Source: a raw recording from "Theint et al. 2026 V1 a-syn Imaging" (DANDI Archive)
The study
Lewy body dementias involve alpha-synuclein aggregates in cortical neurons and impaired visual perception. Thy1-jRGECO1a mice were injected in primary visual cortex (V1) with alpha-synuclein pre-formed fibrils, which seed aggregates, or a control solution, then imaged awake through a cranial window over the following months.

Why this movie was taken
It is one of many recordings made to compare spontaneous and visually evoked activity. Here the head-fixed mouse faces a black screen, 1 month after injection; the file does not say which injection it had. Two-photon imaging of upper-layer V1 shows jRGECO1a, a red calcium indicator that brightens in neurons and their processes when they fire; aggregates are not reported. Left: fluorescence. Right: rise above each pixel's 30th percentile in this clip (0 to +93%), smoothed, with dim pixels damped; faint flickering grain is photon noise. The clip covers 0 to 59.6 s in 150 frames, 0.4 s apart, each averaging 4 raw frames (10 Hz), so fast events are blurred. Pixels are 1.1 µm. Frames were rigidly aligned (largest shift 9 raw px); motion in depth remains and bleaching is uncorrected. The excerpt was not chosen for its content and may be uneventful.

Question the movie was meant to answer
What spontaneous neuronal activity occurs in this field of V1, and where and when?

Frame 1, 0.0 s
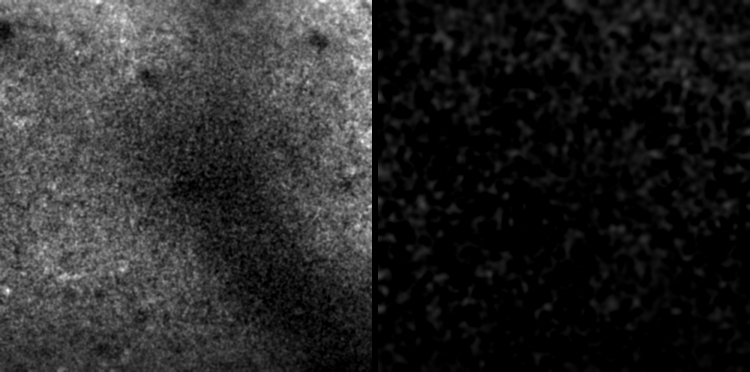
The field is upper-layer visual cortex in an awake mouse. Thy1-driven jRGECO1a labels mostly projection neurons, so pyramidal cells and their dendrites should dominate. When these cells spike, calcium enters through voltage-gated channels, binds the indicator and brightens it, then is pumped out; in Thy1-jRGECO1a mice the V1 signal halves in only about 0.11 to 0.18 s (PMC6181368), so one 0.4 s frame can hold most of an event. Synaptic input and dendritic spikes can also raise calcium in dendrites. With only a black screen in view, activity should come mainly from recurrent circuits, long-range and thalamic input, and changes in arousal or movement. The mouse's injection is unknown, so nothing here can be assigned to pathology.

At the start, neuropil, the dense mesh of dendrites and axons, supplies most of the fluorescence. The short bright streak at lower left is probably a row of adjacent cell bodies, each about 10 µm across; most other somata are still lost in photon noise. A broad dim diagonal band is probably the shadow of an overlying blood vessel, and the small dark spots may be vessels in cross-section or unlabelled cells. The population looks quiet, with no soma, dendrite or neuropil patch clearly active.

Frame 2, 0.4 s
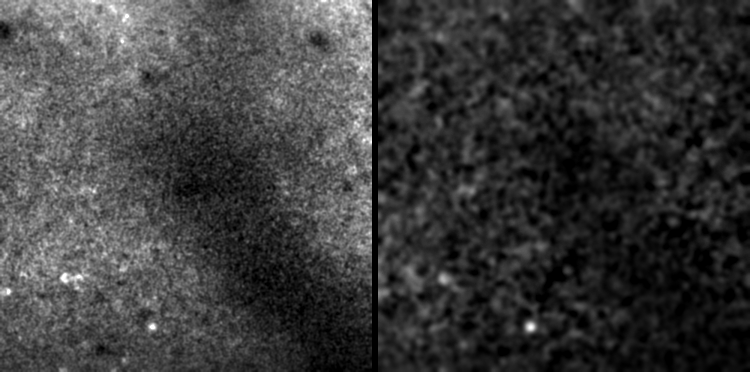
A small neuron or thick process near the lower edge, left of the vessel shadow, has probably just fired. It rises about 60% above its surroundings within one 0.4 s step, as calcium entry during a short spike burst could do. It is only about 8 µm wide at half height, so it may be a cell cut off-centre or a dendrite in cross-section. One soma in the lower-left row is also about 40% above its usual level. The dark profiles keep their contrast, so there is no sign that the tissue has changed plane; apparent changes in the fine texture are within photon noise.

At the same moment fluorescence rises across the whole field, by about 13%. Synchronous input to many dendrites and axons would brighten the neuropil this way, and in V1 neuropil signals are known to be coherent over at least 200 µm (PMC5519560). A fluctuation in excitation could also do it. Decay over the next frames, with different time courses in cells and neuropil, would favour calcium.

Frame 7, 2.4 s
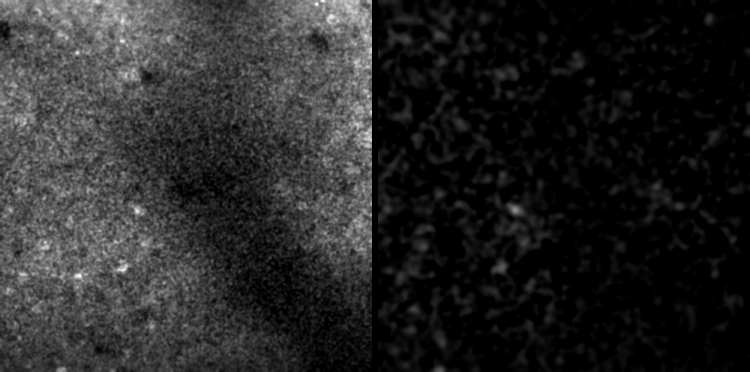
Several neurons fire in turn on the left side of the field, each rising and fading at a fixed place. The spot near the lower edge fell from about 64% to 25% by 0.8 s and to baseline by 1.2 s, as clearance of a brief calcium transient should look. A far-left cell rose to about 60% at 1.2 s, stayed high to 2.0 s and was at baseline by 2.4 s. A small body between it and the vessel shadow followed nearly the same course from 0.8 to 2.0 s. Activity lasting more than a second in a fast indicator implies continued spiking rather than one burst. A lower-left cell joined at 2.0 s, at nearly 70%, and had halved by 2.4 s.

Two cells close to the shadow took turns, one at 1.2 and 2.0 s, the other at 1.6 and 2.4 s. They lie more than 30 µm apart and neither moves, so they are probably separate neurons with different spike times.

The field-wide signal declines in steps over about 2 s, more like a waning neuropil response than a sudden displacement.

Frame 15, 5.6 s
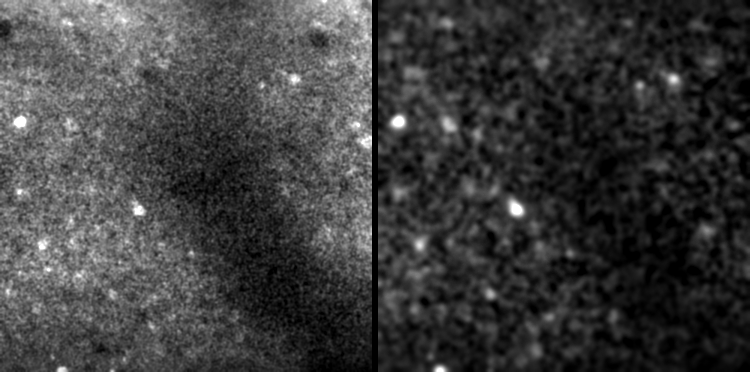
A group of neurons fires together at 5.6 s, the first clear population event. Within one 0.4 s step about eight cell-sized bodies on both sides of the vessel shadow rise more than 40% above their surroundings. The brightest, just left of the shadow and at the far left, reach about 80% and 60%. The neuropil rises with them, by about 14%. Common excitatory input, or a brief change in arousal or movement acting through neuromodulators, could recruit separate cells this synchronously; the recording cannot say which.

The interval before was quieter but not silent. A cell on the lower border was active around 4.0 to 4.4 s, a lower-left cell flashed at 4.0 s, and two right-edge cells rose near 4.4 to 4.8 s, while the neuropil reached a low near 3.6 s.

Tissue moving through focus explains the burst poorly. The dark profiles and the resting cells between the active ones keep their places and contrast, whereas a shift would change all of them. Decay at the same sites would confirm firing.

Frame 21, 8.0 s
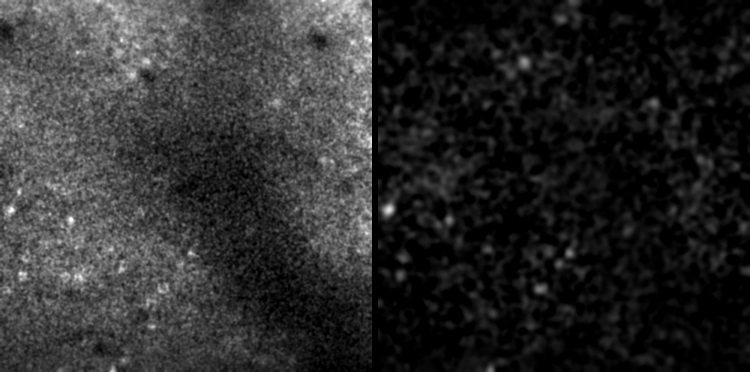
The shared burst runs for just over a second and then ends together, so these neurons probably received a common episode of drive. The bodies are about 10 to 12 µm across, as expected of cell bodies, and several show as faint rings before and after, because jRGECO1a is kept out of the nucleus. The cells beside the vessel shadow, at the far left and at upper right stay 45 to 80% above their surroundings to 6.8 s. One near the top joins at 6.0 s, and two more on the left peak at 6.8 s. By 7.2 s most have fallen by half or more, and by 7.6 s most are near baseline. An indicator that halves in 0.11 to 0.18 s in these mice (PMC6181368) can empty that quickly once spiking stops, so the shared offset does not require loss of focus.

The left-edge cell runs later: half-risen at 6.8 s, about 90% at 7.2 and 7.6 s, and 70% at 8.0 s. The neuropil also peaks late, about 15% up at 7.2 s, before falling by 8.0 s, so somata and neuropil are not simply brightening and dimming together. Most surrounding cells and dark profiles stay put throughout.

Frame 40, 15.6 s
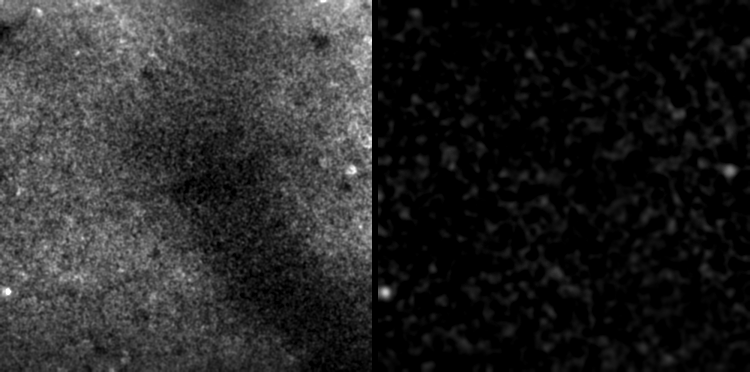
Individual cortical neurons now fire sparsely and at different times. The clearest, right of the vessel shadow, fires twice: about 70% up at 10.0 s, back to baseline by 11.2 s, then about 80% at 12.0 to 12.4 s before fading by 13.2 s. Its ring, a bright cytoplasm around a dark nucleus, is visible before and after, so calcium entry during spike bursts explains it.

The left-edge cell is more active still. After its earlier burst it rises again to 85% at 9.2 s, reaches 58% at 13.2 s and fires strongly at 14.8 s. A far upper-left cell is active from 12.8 s with a peak near 13.2 s, a cell beside the upper-right dark profile flashes at 13.6 s and fades over 0.8 s, and a right-edge cell and a lower-left-edge cell are bright at 15.6 s. Such staggered firing is typical of superficial cortex without visual drive.

The neuropil has its own brief event: a 14% rise across the field at 11.2 s that is over within 0.4 s, with few cells taking part.

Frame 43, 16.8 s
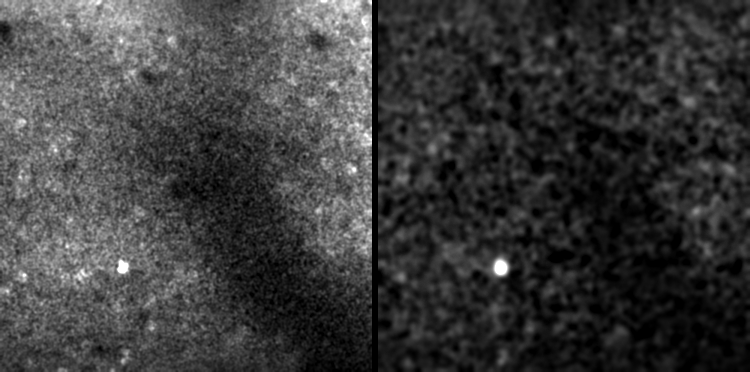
A lower-left neuron fires strongly, the sharpest single-cell event so far. A faint resting ring at 16.4 s, it is about 75% above its surroundings by 16.8 s, and measures about 12 µm across, the size of a soma. A spike burst can load jRGECO1a within one 0.4 s frame. The tissue around it is unchanged and the dark profiles keep their contrast, so a cell being carried into focus is unlikely. Decay in place would settle it.

The lower-left-edge cell shows a longer event. It stays 60 to 70% up from 15.6 to 16.4 s, which in this fast indicator means spiking continued for about a second, then drops to about 10% by 16.8 s. A left-side cell and one at the vessel shadow's margin also rise weakly at 16.0 to 16.4 s.

The neuropil brightens across the whole field by about 13% at 16.8 s, in the same frame as the lower-left neuron but with few other cells joining. Brief shared input to many processes could do this without making most local neurons fire.

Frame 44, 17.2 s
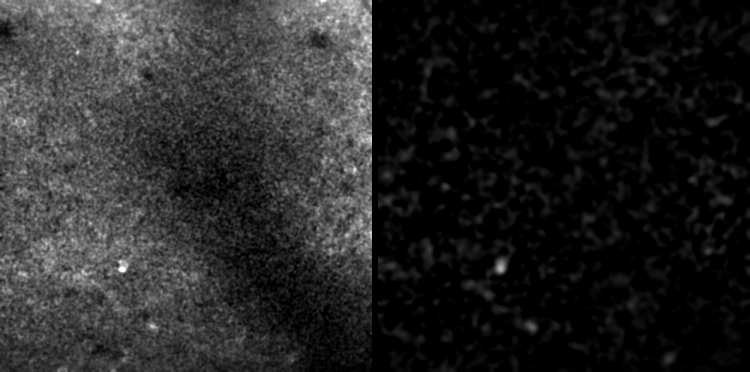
The lower-left neuron is clearing its calcium in place, which supports a spike burst. It has slipped from about 75% to 59% above its surroundings within 0.4 s, and its ring is again recognisable, brighter along one side as it was at rest. The filled appearance at the peak was display saturation, so the change in shape needs no change of plane. A fall slower than the indicator's own decay suggests that some spiking continued. The dark profiles and neighbouring cells hold their places.

The field-wide signal has gone from about 13% up to slightly below baseline in the same step. That is fast but possible for neuropil calcium: with a half-decay of 0.11 to 0.18 s (PMC6181368), less than a quarter of a brief event should remain after 0.4 s. A flicker in excitation cannot be excluded. Because the whole field dims, cells look weaker in the activity map than they are relative to their surroundings. A small spot below the neuron rose weakly; otherwise the population looks quiet.

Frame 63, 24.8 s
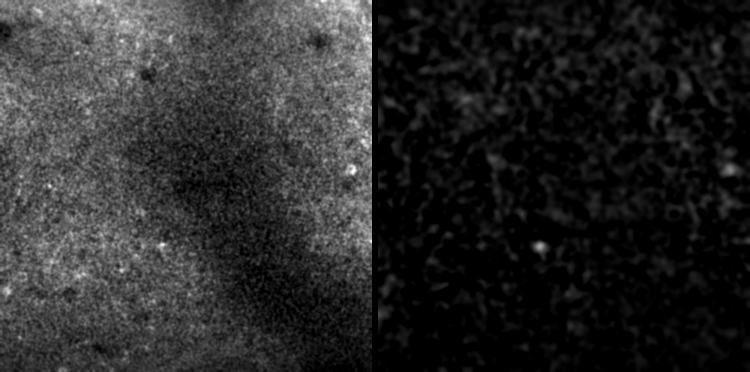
A few neurons now fire repeatedly. The lower-left-edge cell has its longest bout, 54 to 82% above its surroundings from 18.4 to 20.4 s, then quickly falls and returns at 23.2 to 23.6 s. Calcium held up for two seconds implies sustained spiking. The right-edge cell, weakly raised at 17.2 s, reaches about 70% at 18.4 s and fades by 19.6 s, fires again at 22.8 to 23.2 s, and is raised once more at 24.8 s. Its bright rim around a dark centre marks a soma. A third cell on the left is active from 18.8 to 20.0 s and flares to about 95% at 23.2 s. A cell beside a small dark profile near the top peaks at 22.0 s, and the earlier lower-left neuron gives a shorter flash at 24.0 s. A cell left of the vessel shadow rises through 24.4 s to about 63% at 24.8 s.

These cells keep different schedules while the tissue between them is unchanged, so movement in depth explains little of it. The neuropil rises by no more than about 8%, with no lasting population event.

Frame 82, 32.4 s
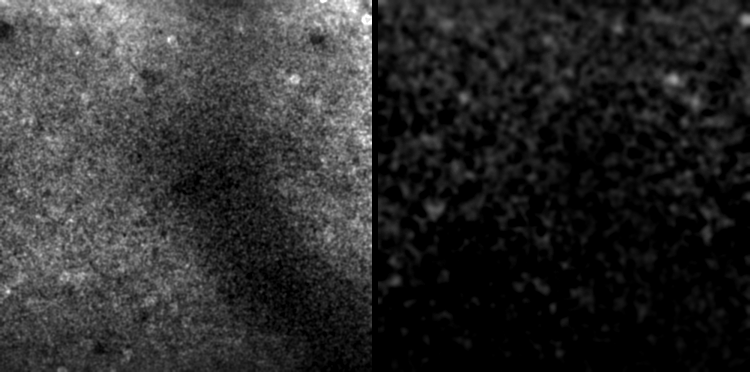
Firing stays sparse and moves from cell to cell. The cell left of the vessel shadow was still about 54% up at 25.2 s and cleared by 26.0 s. The right-edge cell fires again at 26.4 s and, weakly, at 31.2 s. The far-left cell that took part in the burst at 5.6 s flashes alone at 29.6 s, reaching about 63% and decaying over the next second. The left-edge cell peaks at 30.4 s, and the lower-left-edge cell at 32.0 s, dropping sharply by 32.4 s. At 32.4 s a soma at upper right is modestly raised. Ring-shaped resting somata fade into photon noise in the dimmer frames but stay in place.

The neuropil is 8% up for about a second from 26.4 s and falls away in steps by 28.4 s, a slower course than the single-frame flashes and a better case for shared synaptic activity. At 32.4 s the rise is regional: about 10% across the upper third while the lower third is below baseline. Local neuropil activity could do this, but lines are scanned in sequence, so a brief whole-field change could look similar.

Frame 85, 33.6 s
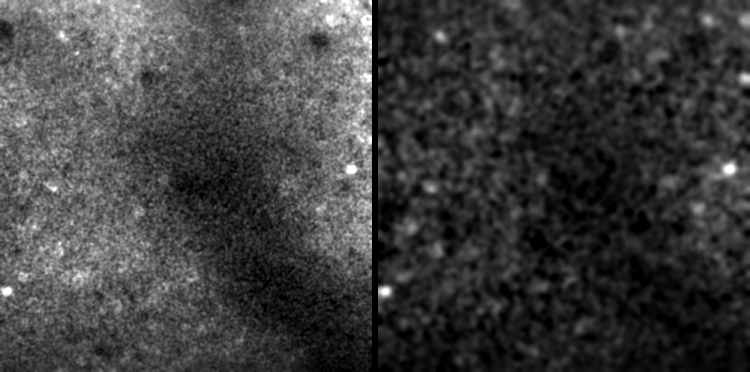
A second, smaller group event builds over 33.2 to 33.6 s. The right-edge cell that has fired several times before jumps from about 15% to 73% above its surroundings by 33.2 s and has already eased to about 43% by 33.6 s, although saturation hides this in the activity map. The lower-left-edge cell rises in two steps, to 36% and then 63%, and a body on the right border is about 50% up in both frames. A small body near the upper-right corner begins to rise at 33.6 s. Different onsets at fixed sites fit separate neurons loading calcium from spikes.

The neuropil climbs with them, by 8% and then 15%, slightly more on the right, where more of the active cells lie. Shared excitatory input, perhaps with a change in arousal or a body movement, could drive both. The dark profiles and resting somata keep their contrast, so refocusing is not needed to explain the gain.

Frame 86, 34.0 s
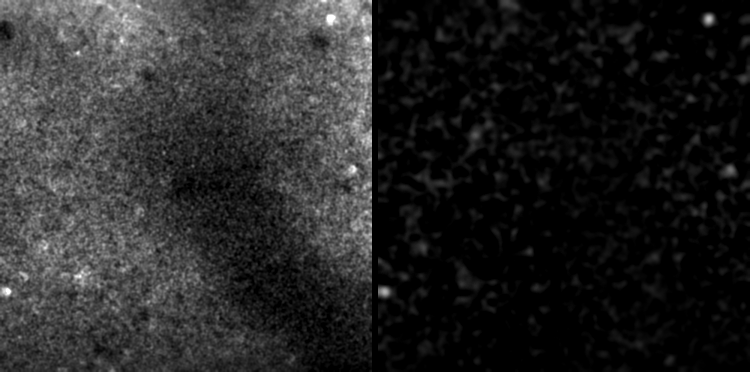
The neurons of this event now follow separate courses, as independently spiking cells should. The lower-left-edge cell is still about 60% above its surroundings and the right-edge cell about 40%, both nearly unchanged since 33.6 s, so these cells are probably still spiking. A body on the right border has fallen by about half. Meanwhile the small body near the upper-right corner has doubled, from about 32% to 62%, so it fires later than the rest.

The neuropil signal has dropped from about 15% up to just below baseline in one step. This dims everything in the activity map and makes the two persisting cells look weaker than they are. The divergence matters: the shared neuropil signal has ended while individual somata hold or rise. A single focal shift would not leave some cells steady, one brighter and one dimmer at fixed positions. A rapid end to common input, cleared by an indicator that halves in under 0.2 s in these mice (PMC6181368), would fit, though an excitation flicker cannot be excluded for the field-wide part.

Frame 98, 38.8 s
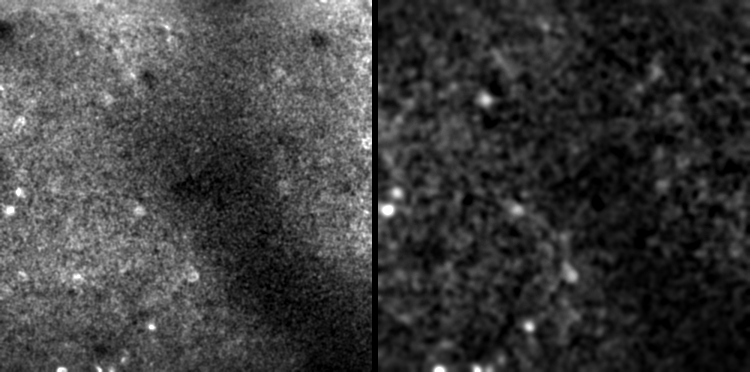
After a lull, a second strong population event builds. The cells bright at 34.0 s faded at different rates, the lower-left-edge one by 34.4 s, the right-edge one over about 1.5 s. A cell on the right border then stays 25 to 43% up from 34.8 to 38.4 s, which suggests continued firing.

From 36.8 s neurons join in sequence: one at upper left peaks at 37.6 s near 75%, one left of the vessel shadow at the same time, one near the lower edge from 38.0 s, and several at the left edge, lower border and left centre at 38.8 s. The three adjacent left-edge sites are separate somata with staggered onsets. About 15 cells exceed 40% across this event. Roughly six were also in the burst at 5.6 s, more than the two expected by chance, and the overall pattern is more like that burst than any other period, so a loosely recurring ensemble is probable; such groups are known in spontaneous V1 activity (PMC8376248).

The neuropil climbs with them to about 14% over 2 s, a course that favours real activity. A thin curved track beside the shadow lights up at 38.8 s, probably a dendrite.

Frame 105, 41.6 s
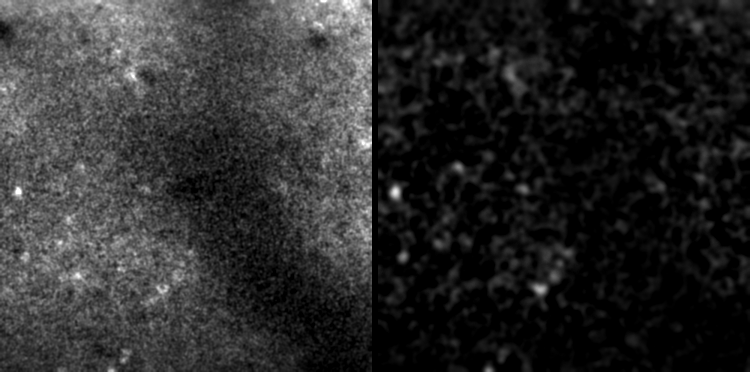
The population event fades and is followed at once by another, with the strongest single-cell response so far. At 39.2 s the left-edge and lower-border cells are still 60 to 75% up and the neuropil 8%, so the decline after 38.8 s was gradual. At 40.4 s the neuropil jumps again, to about 14%, and takes over a second to settle. In that frame a lower-edge cell leaps from baseline to about 120% above its surroundings, falling to 80% and then 33%, the in-place decay of a large spike burst. A lower-left cell and one at the upper left edge are active with it.

A soma beside the vessel shadow then fires: near baseline at 40.4 s, 55% at 40.8 s, about 100% at 41.2 s and 65% at 41.6 s, with its rim recognisable. At the left edge the inner of two neighbouring cells rises to nearly 70% by 41.6 s without its neighbour. The right-border cell is also active from 39.6 to 40.8 s.

The resting texture is slightly less distinct from 39.2 to 40.8 s, so a small shift in depth is possible, but it cannot explain cells peaking at different times.

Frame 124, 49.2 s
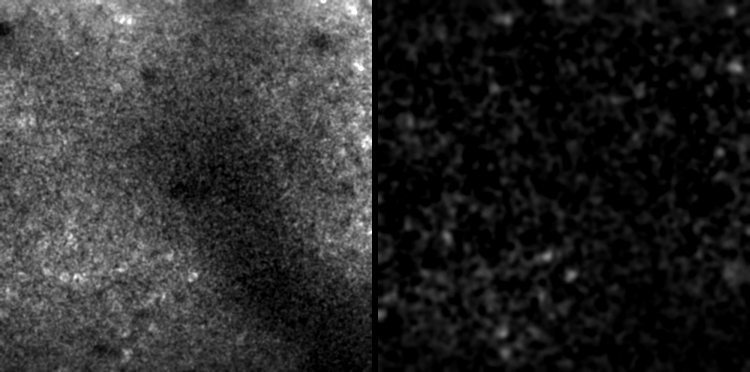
A handful of neurons fire in repeated bouts while the neuropil stays quiet, never more than about 6% up. The lower-edge cell is the most active: it peaks at 43.2, 45.2 and 47.6 s, the last two near 100 to 120%, and nearly returns to baseline at 46.4 s. These dips show separate bursts rather than a steady bright body. A ring-shaped soma at the shadow's margin climbs from 32% at 47.2 s to 90% at 48.0 s and decays through 56% to 45% by 49.2 s, a clear transient. A smaller body nearby peaks at 42.4, 44.4 and 45.6 s; both cells are visible at rest, so their alternation reflects different spike times rather than rocking. A cell left of the shadow brightens near 42.8, 45.2 and 48.4 s, and the right-border cell at 42.4 to 43.2 s and again at 44.4 to 45.2 s.

The soma that fired at 41.2 s had cleared by 42.8 s. A body in the upper-right corner behaves differently: it rises by 42.4 s and mostly stays 25 to 40% up. That could be prolonged firing, or a small lasting drift in depth, because the resting texture has also changed slightly.

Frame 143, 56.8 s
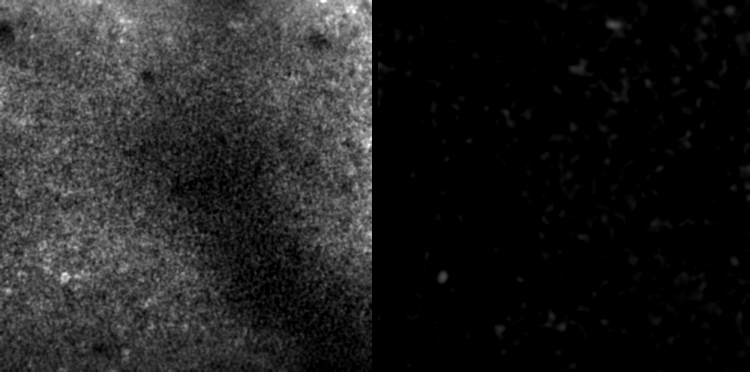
Three neurons fire strongly and partly together between 50 and 53 s. A ring-shaped soma toward the right edge fires twice: about 90% at 51.2 s, 17% at 52.0 s, 87% at 52.4 s, and baseline by 53.6 s. Two separate rises from near baseline at a fixed site mark two spike bursts. The lower-edge cell reaches 78% at 50.4 s, dips, and climbs to about 130% at 52.8 s before falling to a third by 53.6 s. The soma at the shadow's margin peaks at 52.8 s near 90%, with a smaller neighbour. The neuropil is 9% up at 52.4 s, so shared input is plausible.

Smaller events follow. A body near the lower edge flashes for a single frame at 55.2 s, a lower-left cell is modestly active at 55.2 to 55.6 s, and the neuropil rises 11% at 56.0 s as the lower-left-edge cell fires. One soma in the lower-left row rises to about 70% at 56.4 s and is still about 50% up at 56.8 s, although the whole field has dropped 8% below baseline. That contrast separates a cell's own calcium from the field-wide signal.

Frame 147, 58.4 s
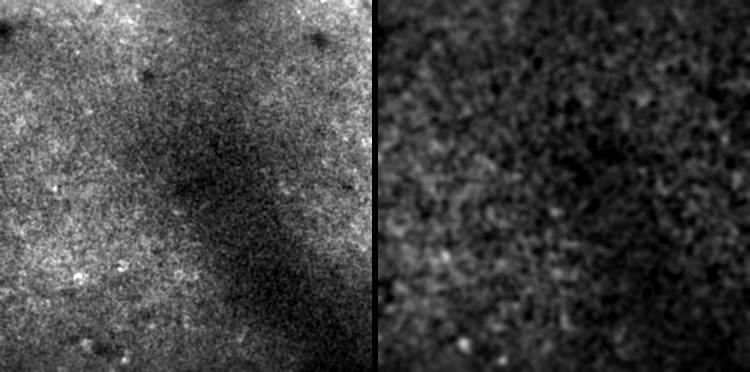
One burst finishes clearing, another cell fires briefly, and then the neuropil brightens. The lower-left soma declines in place from 45% at 57.2 s to 29% at 57.6 s and baseline by 58.0 s; its bright neighbour stays level, so this is decay within one cell, prolonged by continued spiking. A body left of the vessel shadow, about 10 µm across, flares to about 70% at 57.6 s, is at 30% by 58.0 s and gone by 58.4 s. That fall is easily within the speed of calcium clearance with a half-decay of 0.11 to 0.18 s (PMC6181368). A smaller spot near the top is weakly raised at 57.6 and 58.0 s.

At 58.4 s fluorescence rises across the field by about 16%, from a level below baseline, the largest field-wide rise of the clip. It is stronger on the left, about 20%, than on the right, about 12%. Unevenness of this kind suggests activity in the tissue more than a change in excitation, and the resting texture does not change, so movement is unlikely. A cell near the lower edge rises from 34% to 58% in the same frame, so shared input to neuropil and some somata is the likeliest reading.

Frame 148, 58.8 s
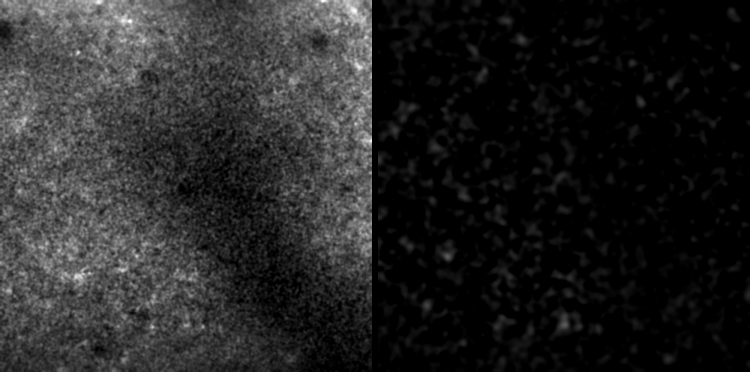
The neuropil response was brief: the rise at 58.4 s is over within one 0.4 s step, leaving the field slightly below baseline. With a half-decay of 0.11 to 0.18 s in Thy1-jRGECO1a mice (PMC6181368), only about 8 to 20% of a synchronous event should survive that long, so a short population input is a sufficient explanation. A sudden change in excitation is the main alternative. Movement is less likely, because the resting somata and dark profiles keep the same contrast within photon noise.

Two sites outlast the field-wide collapse, as spiking cells should. The cell near the lower edge has fallen from about 58% to 19% at the same place, the course expected of a burst being cleared. A small lower-left site keeps most of its rise, about 33% against 39% before, so it is probably part of a soma or a process that is still active. Both look weak in the activity map because the whole field has dimmed around them. No new neuron is clearly firing.

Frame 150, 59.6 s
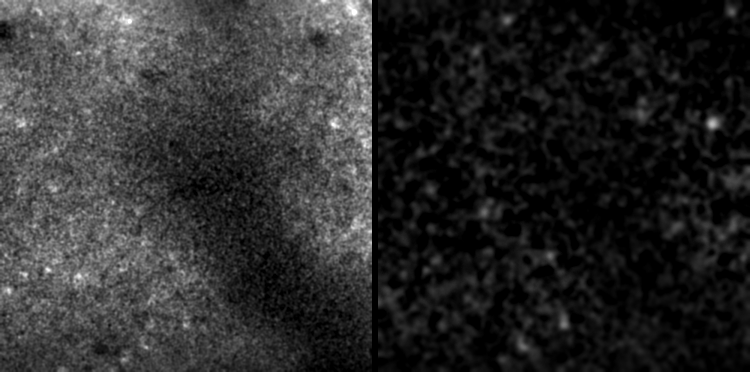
The recording ends as a neuron toward the right edge fires again. It is the ring-shaped soma that burst twice at 51.2 and 52.4 s: 30% above its surroundings at 59.2 s and 65% at 59.6 s, the brightest site in the activity map. Calcium entry during spiking fits a rise at a site with that history, although its decay is not recorded. A small body low down beside the vessel shadow peaks at 59.2 s, near 64%, and eases by 59.6 s. A cell at far upper left, active earlier near 13 s, flashes only at 59.2 s. The resting texture is stable, so these look like local firing.

The neuropil recovers gradually, by about 3% at 59.6 s, with no new flash.

Overall, superficial V1 in front of a black screen shows mostly sparse, staggered firing, with several cells bursting repeatedly. It is broken by two episodes in which many cells fire together, near 5.6 to 7 s and 37 to 39 s, and by short field-wide neuropil flashes. Depth movement is slight and leaves most single-cell events credible.

